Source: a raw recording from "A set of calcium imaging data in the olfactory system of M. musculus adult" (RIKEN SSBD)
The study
In vivo two-photon GCaMP imaging of the adult mouse olfactory system (sensory neuron cell bodies, their axon terminals in glomeruli, mitral/tufted cells), comparing activity during nasal airflow and during odors at several dilutions.

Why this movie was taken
It is one trial of many, the increased-airflow condition; a benzaldehyde 1:2000 movie has the same layout. It was not chosen for what it shows and may be uneventful. The site is olfactory bulb glomeruli, thought to be mitral/tufted cell dendrites (inferred). GCaMP variant, genotype and flow rates are not given. Artificial sniffing, one cycle per 0.6 s (inferred), about 5.5 frames. Both panels show the same 473 x 24 µm strip, 0.66 µm per pixel, enlarged 3x. Top, gray: fluorescence, lightly smoothed. Bottom: dF/F against the 36-41 s mean, 4 µm blur; black no change, red +30%, yellow +80%, white +150% or more, blue -25%, cyan -50%. 257 frames, 0.109 s apart, each the mean of 3 scans, cover 36.0-63.8 s of a 70 s recording. Stimulus times are not recorded; onset near 43 s (about frame 64) is inferred from other sampled trials, and the end is unknown. No motion or bleaching correction, so tissue shifts can mimic signal; detector offset is not subtracted. No clock or scale bar is visible in the frames supplied.

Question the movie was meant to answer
Does fluorescence in this strip change when nasal airflow is increased, and if so where, when and in which direction?

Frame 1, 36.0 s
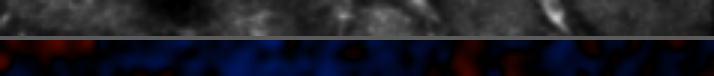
This strip crosses the glomerular layer of a mouse olfactory bulb, where axons of olfactory sensory neurons expressing the same receptor converge and release glutamate onto the apical dendritic tufts of mitral and tufted cells. GCaMP probably sits in those dendrites, so its fluorescence reports calcium entering through NMDA receptors and voltage-gated channels when the tufts are excited. Periglomerular and short-axon cells restrain this drive, partly by presynaptic inhibition of the sensory terminals. In other work, rodent sensory neurons report mechanical as well as odor stimuli (PMC12506969), so stronger flow could excite some glomeruli while lateral inhibition quiets others; this trial tests for either outcome.

For now the bulb is in its pre-stimulus state under artificial sniffing. Diffuse, mottled neuropil fits dendritic tufts. A brighter tapered structure, the tapered process, is about 10 µm wide with a dimmer centre, so it is probably a juxtaglomerular cell body, perhaps a tufted cell, narrowing into its dendrite. A dark gap could be a vessel or unlabelled tissue. Most of the strip lies slightly below its own 36–41 s mean, and no glomerulus-sized domain is strongly active. These weak differences could reflect the phase of the sniff cycle, spontaneous activity or noise; a single frame cannot separate them.

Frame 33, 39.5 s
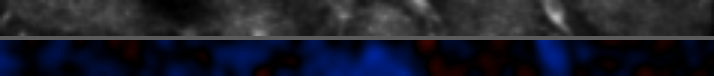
The bulb is already following the artificial sniff before the probable stimulus. The rounded, brighter neuropil domain, probably a glomerular tuft, rises and falls once per 0.6 s, from troughs about 6–12% below its mean to peaks of up to about 10% above it (averaged over the domain), with peaks near 36.8, 37.3, 38.0, 38.5 and 39.1 s; at 39.5 s it is in a trough. Inhalation-timed glutamate release from its sensory axons is the simplest explanation, since airflow alone can excite some sensory neurons. The patch of mottled neuropil nearer the dark gap shows a weaker version, while the neuropil between the rounded tuft and the tapered process stays flat, so the rhythm belongs to particular tufts and not to the illumination.

No domain yet switches into a sustained excited or suppressed state. A patch beside the dark gap rises at 36.5 s and is gone by 37.2 s, where dim baseline fluorescence inflates dF/F. The tapered process dips by under 10% from 38.8 s, within its own flicker. These rhythms and fluctuations set the level an airflow response must exceed.

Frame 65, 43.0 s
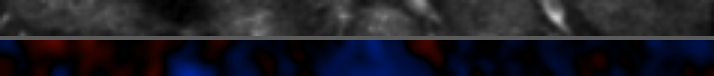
The bulb reaches the inferred onset of stronger airflow (about 43 s) still in its sniff-paced baseline. The rounded tuft keeps its 0.6 s rhythm, with peaks of about 5–10% near 39.7, 40.2, 40.9, 41.5, 42.1 and 42.7 s and troughs of about −4 to −9% between; at 43.0 s it is heading into a trough, so its dip is a phase of the sniff and not airflow-driven inhibition.

The mottled tuft produces one larger spontaneous event: it climbs to about 17% above its mean at 40.3 s and needs about 0.4 s to subside, then makes a smaller rise of about 9% at 42.2 s. Because its neighbours barely join in, a burst of input or spiking in that glomerulus is likelier than a shift of the whole strip. The broad domain on the far side of the dark gap only wanders within about 7% of its mean.

The tapered process varies within about 7%, in part with the sniff. A response to airflow must therefore exceed roughly 10% in the rounded tuft and 17% in the mottled one, or outlast a sniff.

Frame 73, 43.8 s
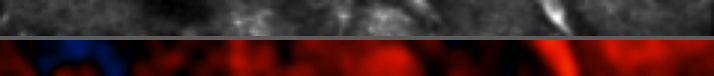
Several tuft regions now brighten together, the first candidate airflow response, about 0.8 s after the inferred onset. The neuropil beyond the tapered process is near its mean until 43.6 s, lifts to about 5% at 43.7 s and averages nearly 20% at 43.8 s, far outside its own earlier range of about ±3%. The rounded tuft reaches 19%, twice its earlier peaks, and the mottled neuropil nearer the dark gap 11%, while the broad domain across the gap stays partly below its mean. A jump this fast fits synchronous glutamate release from sensory terminals onto dendrites, probably through stronger mechanosensory or odor-like input on an inhalation.

The rounded tuft dips at 43.1 s, peaks at 43.3 s, dips again at 43.6 s and then rises, so the response begins on the rising phase of its ongoing sniff rhythm.

The tapered process edges up to about 10% from 43.4 s, barely above its flicker, then jumps to about 30% at 43.8 s. The neuropil between it and the rounded tuft moves by only a few percent, so the brightening is not uniform. Persistence over further sniffs is the next test.

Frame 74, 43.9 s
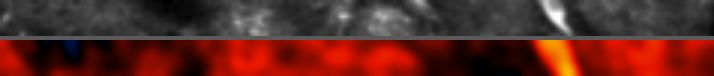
The tuft excitation keeps building and spreading, still within one sniff of the first candidate response. In a single 0.109 s frame the neuropil linking the mottled patch and the rounded tuft goes from about 10% to nearly 25% above its mean, so the two now form one active stretch; the neuropil beyond the tapered process also reaches about 25%. The broad domain across the dark gap loses most of its below-mean area and turns positive at its far end. The neuropil between the rounded tuft and the tapered process stays near its mean, which argues against a uniform brightness change and suggests uneven sensory drive between tufts.

The tapered process climbs furthest, to roughly 50–60%, across its full width and with its outline in place. That favours calcium entry, probably from spikes in a juxtaglomerular cell, over a sideways shift, though a focus change could still add to it. No new inhibition appears. Whether this outlasts the sniff is still untested.

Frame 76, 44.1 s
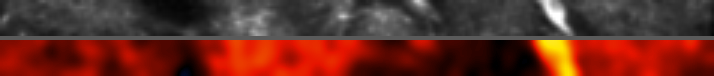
The tufts now part company: the rounded tuft relaxes while the mottled neuropil nearer the dark gap stays excited. The rounded tuft falls from about 30% above its mean to roughly 10–15% in two frames, as the mottled patch rises to about 40% at 44.0 s and largely holds. This corrects the earlier "one active stretch": the active neuropil now stops short of the rounded tuft, so they probably belong to different glomeruli or dendrites with different input timing.

The rounded tuft's peaks, at 43.3 and about 43.9 s, lie one sniff apart, consistent with sniff-locked drive. Its fall is fast for GCaMP decay and its fine texture fades too, so focus change may contribute.

The tapered process reaches about 80% and holds. Its rise since 43.4 s now spans more than one sniff and exceeds baseline flicker, making it the strongest response candidate, probably accumulating calcium over repeated spikes. The domain across the gap turns weakly positive; no sustained suppression appears.

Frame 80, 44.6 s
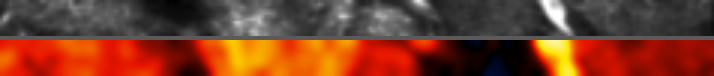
The excitation passes the persistence test in the mottled tuft, which builds on a new sniff instead of resetting. It holds at about 30% through 44.3 s, then climbs to about 55% by 44.6 s, locally near 70%. This staircase fits repeated sensory glutamate release adding calcium before GCaMP has decayed. The active domain has sharp borders and spans roughly 95 µm, toward the large end for a mouse glomerulus (median effective diameter about 78 µm, PMC12686850), so it is either one glomerulus's dendrites sharing input or two neighbours responding alike.

The rounded tuft instead falls to about 7% at 44.3 s and rebounds to nearly 30% by 44.5 s. Peaks near 43.3, 43.9 and 44.5 s keep its sniff rhythm on a raised level, although airflow-linked focus shifts could keep the same rhythm.

The domain across the gap strengthens to about 35%, while neuropil beyond the tapered process slips from 25% to 20%; that process edges toward 90–100%. Opposite trends argue against uniform brightening. The neuropil beside the process stays within a few percent of its mean, giving no sign of inhibition.

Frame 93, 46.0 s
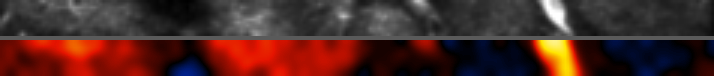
The excitation is now fading at different rates in different tufts, with each sniff still riding on the decline. The mottled tuft peaks near 44.7 s at about 55% and falls to about 25% by 46.0 s, with partial rebounds at 45.2 and 45.8 s. The domain across the gap holds longer, at about 45% from 44.8 to 45.3 s with local patches near 80%, before falling to about 23%. The neuropil beyond the tapered process returns to its mean. Falling glutamate drive and calcium clearance would fit, probably through receptor adaptation and presynaptic inhibition of sensory terminals.

The rounded tuft does not share this run-down. It swings from about 3–10% in its troughs to 20–27% at its peaks, 45.1 and 45.8 s included, so both its peaks and its troughs sit above their earlier levels while the swing stays full.

The tapered process stays near 80–90% with small sniff-paced ripples, as in a cell that keeps firing. An end of the airflow alone would not explain falling tufts beside a process this steady. Neuropil between it and the rounded tuft stays within a few percent of its mean, and a dim spot in the dark gap dips; neither establishes inhibition.

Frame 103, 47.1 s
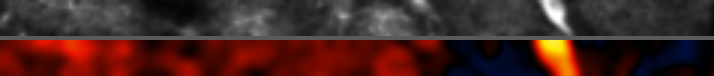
The bulb settles into a sniff-paced state on top of the fading response. The rounded tuft rises from its mean at 46.1 s to about 21% at 46.3 s, falls back by 46.6 s, peaks again at 23% at 46.9 s and drops by 47.1 s. These peaks lie one sniff apart and extend the series, and the tuft's level averaged over a sniff remains about 12% above the pre-stimulus one. Each inhalation probably delivers a brief glutamate pulse to dendrites that are also held at raised calcium, although the quick falls still allow a rhythmic focus shift.

The mottled tuft pulses in step but more shallowly on its decline, about 27% at 46.3 s, 15% at 46.6 s, 23% at 46.9 s and 13% at 47.1 s, while the domain across the gap declines more smoothly to about 15–20%. Fading sensory drive plus calcium clearance would fit both.

The tapered process begins to ease, from about 80% to 60–65% averaged over its body, yet outlasts the tufts' peak: sustained but adapting firing is likely. The dark gap's dip vanishes by 46.5 s, and the neuropil beside the process does not deepen, so inhibition remains undemonstrated.

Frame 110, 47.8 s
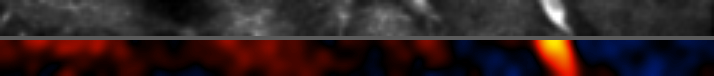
The rounded tuft goes through one more full sniff cycle with little loss of amplitude, while the slower airflow-timed excitation in its neighbours keeps draining away. Its calcium signal falls almost to its mean by 47.3 s, climbs over two frames to about 23% at 47.5 s, then sinks over about 0.3 s to near its mean by 47.8 s. A fast rise and slower fall fit a glutamate burst on each inhalation followed by calcium clearance. The mottled tuft follows weakly, reaching about 14% at 47.6 s, so it may receive weaker or slightly later input. The domain across the gap declines to roughly 10%.

The tapered process keeps time too, from about 64% at 47.1 s to 54% at 47.3 s, back to 64% at 47.6 s and 51% at 47.8 s. Its peaks trail the rounded tuft's by about 0.1 s, as expected of a cell driven to spike by inhalation-timed input; a lasting focus shift alone would not add such a ripple.

Neuropil beyond the process shows a faint rhythm of a few percent, dipping at 47.3 and 47.8 s. Because it is nearly in phase with the tufts, shared sniff-locked input or slight tissue movement is likelier than lateral inhibition, which remains unproven.

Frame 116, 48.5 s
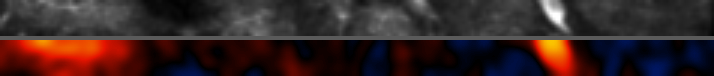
One glomerulus-sized domain now fires up again by itself, about 5 s after the inferred airflow onset. The domain across the dark gap, which had faded to about 10%, climbs over three to four frames from 48.2 s to about 26% by 48.5 s, with patches of 45–60%, and ends sharply at the gap. I described this excitation as simply draining away; for this domain, that was premature.

The rise comes as the other tufts relax. The rounded tuft climbs from near its mean to just over 20% at 48.1–48.2 s, one sniff after its 47.5 s peak, then returns to its mean by 48.5 s. The mottled tuft follows weakly and fades. Simultaneous input common to all tufts therefore cannot explain the new rise. Later-arriving sensory input, or a recurrent burst among external tufted and mitral cells, is plausible; a changing airflow or local tilt in focus could also contribute.

The tapered process averages about 50%, with another sniff-timed ripple near 48.3 s, well below its peak, so its drive is adapting. Surrounding negative patches stay weak, so inhibition is still undemonstrated.

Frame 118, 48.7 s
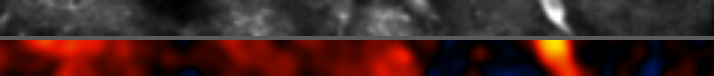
The rounded tuft takes its next inhalation-timed pulse, while the domain across the dark gap is already relaxing from its burst. The tuft jumps from its mean to about 16% in one frame at 48.6 s and reaches about 20% at 48.7 s, about one sniff after its previous peak. Synchronous glutamate release from its sensory axons would explain so abrupt a start. The mottled tuft and the neuropil between them rise together to roughly 10–15%, but the activity stops sharply at the rounded tuft's far edge, where the next neuropil stays at its mean.

The domain across the gap slips from about 26% to 19%. Its burst came about 0.3 s, half a sniff, after the tuft's previous peak and before this one, so which of them leads is ambiguous; different input latencies could set the offset. The tuft is brightest along one edge and its fine texture strengthens with its brightness, as expected when labelled dendrites gain calcium, although a rocking focal plane is not excluded.

The tapered process holds near 50%, and the weak negative patches beyond it shrink, giving no sign of inhibition.

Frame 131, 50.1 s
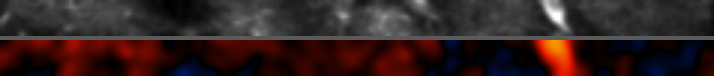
The glomerular domains are now out of step: the rounded tuft is still paced by the sniff, while the domain across the dark gap is high when the tuft is low. The tuft touches its mean at 49.0 s, peaks at about 19% at 49.2–49.4 s, returns to its mean at 49.7 s, peaks again at 23% at 49.9 s and is mostly quiet by 50.1 s. The domain drops to about 11% at 49.1 s, recovers to about 25% at 49.6 s and fades as the tuft fires, so it seems to trail the tuft by 0.2–0.3 s. Different input latencies or local inhibition could set this offset, as could a rocking focal plane.

The mottled tuft dips slightly below its mean at 49.7 s, so its airflow-timed excitation has largely ended. The tapered process continues its gradual decline, from about 52% to roughly 40%, with its sniff ripple, consistent with adapting spikes and calcium clearance. The tissue has crept sideways by only about 1 µm since 46 s, too little to produce the domain-wide pulses. The weak negatives flanking the process spread through 49.7 s, then shrink as the tuft rises, favouring shared rhythm or movement over sustained inhibition.

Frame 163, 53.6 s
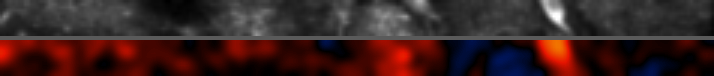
The rounded tuft combines two signals: full pulses on every sniff and a steady elevation beneath them. It peaks at about 20–26% and falls to about 1–5% once per 0.6 s throughout, so its troughs now sit near the level that was its average before the stimulus, and its sniff-averaged signal stays about 10–15% up. The pulses are strongest along the edge nearest the tapered process. Repeated inhalation-timed glutamate release on top of tonic drive would produce this, and the tuft shows no clear adaptation over these 3.5 s.

The mottled tuft keeps no such elevation: it reaches about 15% near 51.2 s, falls to about −6% at 53.3 s, then partly recovers. The domain across the gap fades from about 16% at 51.5 s to near its mean by 53.3 s, rebounding to 10% at 53.6 s. Both fit a largely adapted response with variable input.

The tapered process levels off at about 30–45%, still rippling with the sniff, consistent with continued firing. Neuropil between it and the rounded tuft averages only −2 to −3% at its lowest, so local inhibition there is not supported. Slow tissue creep of 1–1.5 µm continues without steps in these signals.

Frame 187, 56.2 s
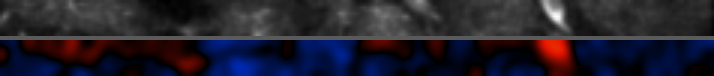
The long elevation that followed the airflow onset now starts to collapse in several structures at once. Until 55.5 s the rounded tuft keeps pulsing to about 17–24% each sniff, with troughs near its mean at 54.5 and 55.0 s, and the tapered process holds at about 22–39%. From about 55.6 s the process falls, reaching about 21% by 56.2 s; the mottled tuft slips from a few percent above its mean to about −8%, and the domain across the gap from 10% at 55.4 s to near its mean. Loss of sensory drive when the stronger airflow stops would explain so shared a change, about 12 s after the rise. In a benzaldehyde trial of the same strip, activity also falls from about 55.5 s, which supports a common stimulus end there, though none is recorded.

The rounded tuft's pulse near 56.0 s still reaches about 19% before the next trough at 56.2 s, so its sniff-timed input continues.

Neuropil between the rounded tuft and tapered process stays near its mean, with no deepening dip. The decrease in the mottled tuft is still small, and one sniff cannot establish inhibition.

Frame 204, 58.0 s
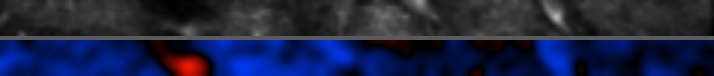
The airflow-timed excitation is now gone, and several structures undershoot while the rounded tuft keeps following the sniff. The tapered process falls from about 20% above its mean to zero by 56.7 s and to about −16% by 58.0 s. The mottled tuft sinks with it to about −15% and the domain across the gap to about −11%. Withdrawal of sensory drive and calcium clearance explain the return to baseline; the undershoot suggests that tonic input or excitability has dropped too, perhaps through depressed sensory terminals or inhibition. The process dims across its body with its outline in place, and the tissue's slow creep levelled off before the fall, so sideways movement does not explain it; a focus change remains possible.

The rounded tuft peaks at about 13–16% at 56.5, 57.1 and 57.7 s and falls to or slightly below its mean between, one cycle per 0.6 s. Its pulses survive but its sniff-averaged level has halved, so the raised component faded with the airflow response.

A small bright structure at the dark gap's edge rises to about 20%, locally 30%, in place, perhaps a small juxtaglomerular cell or a slight focus change.

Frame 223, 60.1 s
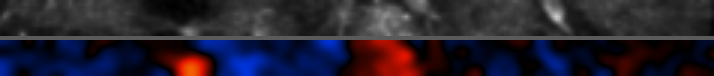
The rounded tuft is still driven sniff by sniff, while its neighbour, the mottled tuft, stays below its pre-stimulus level. The rounded tuft's calcium signal peaks at about 16–18% at 58.3, 58.9, 59.5 and 60.1 s and returns to its mean or just below at 58.6, 59.2 and 59.8 s. This continues the one-per-0.6 s series, as inhalation-timed glutamate release would produce.

The mottled tuft holds at about −10 to −17% through these peaks and troughs, with only a faint sniff rhythm and a sharp border at the rounded tuft. Such persistence makes this more than flicker and the clearest decrease so far. The neuropil flanking the tapered process stays within about 5% of its mean, so general bleaching is an unlikely cause; lost tonic input, depressed sensory terminals or lateral inhibition could do it, as could a local focus change.

The tapered process recovers from about −19% to −5%, and the domain across the gap drifts from −10% to −5%. The small structure at the gap's edge brightens in place to an average of about 45% near 58.6 s, falls to 16% by 59.3 s and rises again to 35% at 60.0 s. Its sideways position barely changes, so firing of a juxtaglomerular cell is plausible, though a slight focus change is not excluded.

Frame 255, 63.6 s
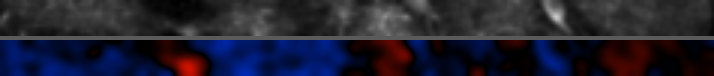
The bulb shows no new response; the rounded tuft keeps its sniff rhythm while its level drifts back to the pre-stimulus one. Its peaks shrink from about 17% to 9–15%, and its troughs sink from about 0% to −6%, so the sniff-averaged signal falls from about 8% to 1–2%. The swing itself stays close to its pre-stimulus size, which suggests that inhalation-timed glutamate release persists after the tonic drive has gone.

The mottled tuft eases only from about −14% to −10%, and the domain across the gap is mostly slightly below its mean. Lower tonic drive, terminal depression or lateral inhibition remains possible. The neighbouring neuropil returns to its mean, so general bleaching does not explain the difference, but a local focus shift could.

The tapered process is back at its mean by 61 s and briefly reaches about 8% at 61.4 s, within its early flicker. The small structure at the gap's edge fades from about 30% to near its mean by 63.0 s, then returns to about 17%; a cell's sporadic activity or a slight focus change would fit either way. The 44–56 s elevation therefore remains the airflow-response candidate.

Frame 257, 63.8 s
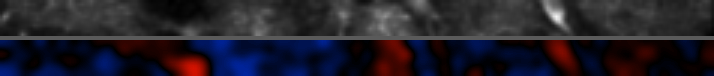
The bulb ends this stretch without a new airflow response. The rounded tuft makes another small sniff-timed rise, to about 6–9% above its mean, so its rhythm is back near its pre-stimulus range. The mottled tuft remains roughly 7–10% below its mean, and the domain across the gap drifts to within a few percent of its own.

Only the tapered process changes sign, from about −5% to +10% in two frames, starting on one flank before spanning its width. A spike could admit calcium that fast, but slight tissue movement would look similar, and the size matches its pre-stimulus flicker. This brief end event says little about its earlier twelve-second elevation, which was several times larger, rippled with the sniff and brightened the body in place.

Overall, rises in the mottled tuft and the domain across the gap, a sustained rise in the tapered process and a raised level under the rounded tuft's sniff pulses all begin near 43.8 s. Together they are good evidence for excitation timed to the airflow. The later undershoot in the mottled tuft is real in this trial, but inhibition stays unproven.

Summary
Olfactory sensory axons release glutamate onto mitral/tufted dendrites in each glomerulus. Calcium entering these dendrites, probably the GCaMP source, reports that drive, while local interneurons restrain it. The rounded tuft pulsed once per 0.6 s sniff from the first frames to the last, by about ±8% before 43 s, as inhalation-timed glutamate release would produce. From about 43.8 s several structures brightened together. The mottled tuft stepped up to about 55% at 44.6 s (locally 70%), then faded to 25% by 46.0 s and toward baseline by 50 s. The domain across the dark gap held about 45% from 44.8 to 45.3 s and rose again to about 26% at 48.5 s. The rounded tuft's pulses grew slightly and rode on an added 10–15% until about 55.5 s. The tapered process, probably a juxtaglomerular cell body and dendrite, reached about 90%, eased to 30–40% with a sniff ripple, and collapsed between 55.6 and 56.7 s. Afterwards the mottled tuft, the domain across the gap and the process undershot by about 10–20%; the process returned to its mean by 61 s, while the mottled tuft stayed about 10% low.

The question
Yes for this trial, though stimulus times are not logged. Fluorescence rises from about 43.8 s in the mottled tuft (peak 44.6 s), the domain across the gap (plateau 44.8–45.3 s), the rounded tuft, the tapered process and, briefly, the neuropil beyond it (25% at 43.9–44.0 s). The 44.6 s frame shows it best. The neuropil between the rounded tuft and the process stays within a few percent, so the change is not uniform. Tuft responses adapt, while the process and the rounded tuft's raised level last about 12 s. The onset is within 0.1–0.2 s of that in the benzaldehyde trial of the same strip, and both decline near 55.5 s, which fits a shared stimulus schedule. The decreases come after 56 s. Slow sideways creep (up to about 1.5 µm) is too small and too gradual to explain these signals, and flat neighbouring neuropil argues against general bleaching; out-of-plane movement is not excluded. Repeats with logged flow would settle the attribution.

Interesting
1. Neighbouring tufts behave differently: the rounded one pulses with every sniff and gains a steady offset, while the mottled one responds and adapts. In the benzaldehyde trial the rounded tuft's pulses shrink to about a third during the response and recover afterwards, so the rhythm is unlikely to be mere movement. Receptors may differ in mechanosensitivity or adaptation. Confidence in the difference is high, in its cause low. Test: vary flow and sniff rate with a calcium-insensitive red reference, then block nasal input.

2. The domain across the gap rises again at 48.5 s and trails the rounded tuft by about 0.2–0.3 s. This could reflect input latency, recurrent bursting or lateral inhibition. Confidence in the offset is moderate to low, because its rhythm is weak. Test: faster imaging aligned to sniff phase, plus glutamate-sensor imaging.

3. The undershoot follows the collapse of the response. Presynaptic depression, lost tonic input or lasting inhibition could produce it; in odor experiments, mitral/tufted calcium suppression was nearly always matched by reduced glutamate (PMC8059884), which favours reduced input. Confidence in the decrease is moderate to high, in its cause low. Test: no-stimulus trials of equal length, axon-terminal imaging and GABA-B blockade.

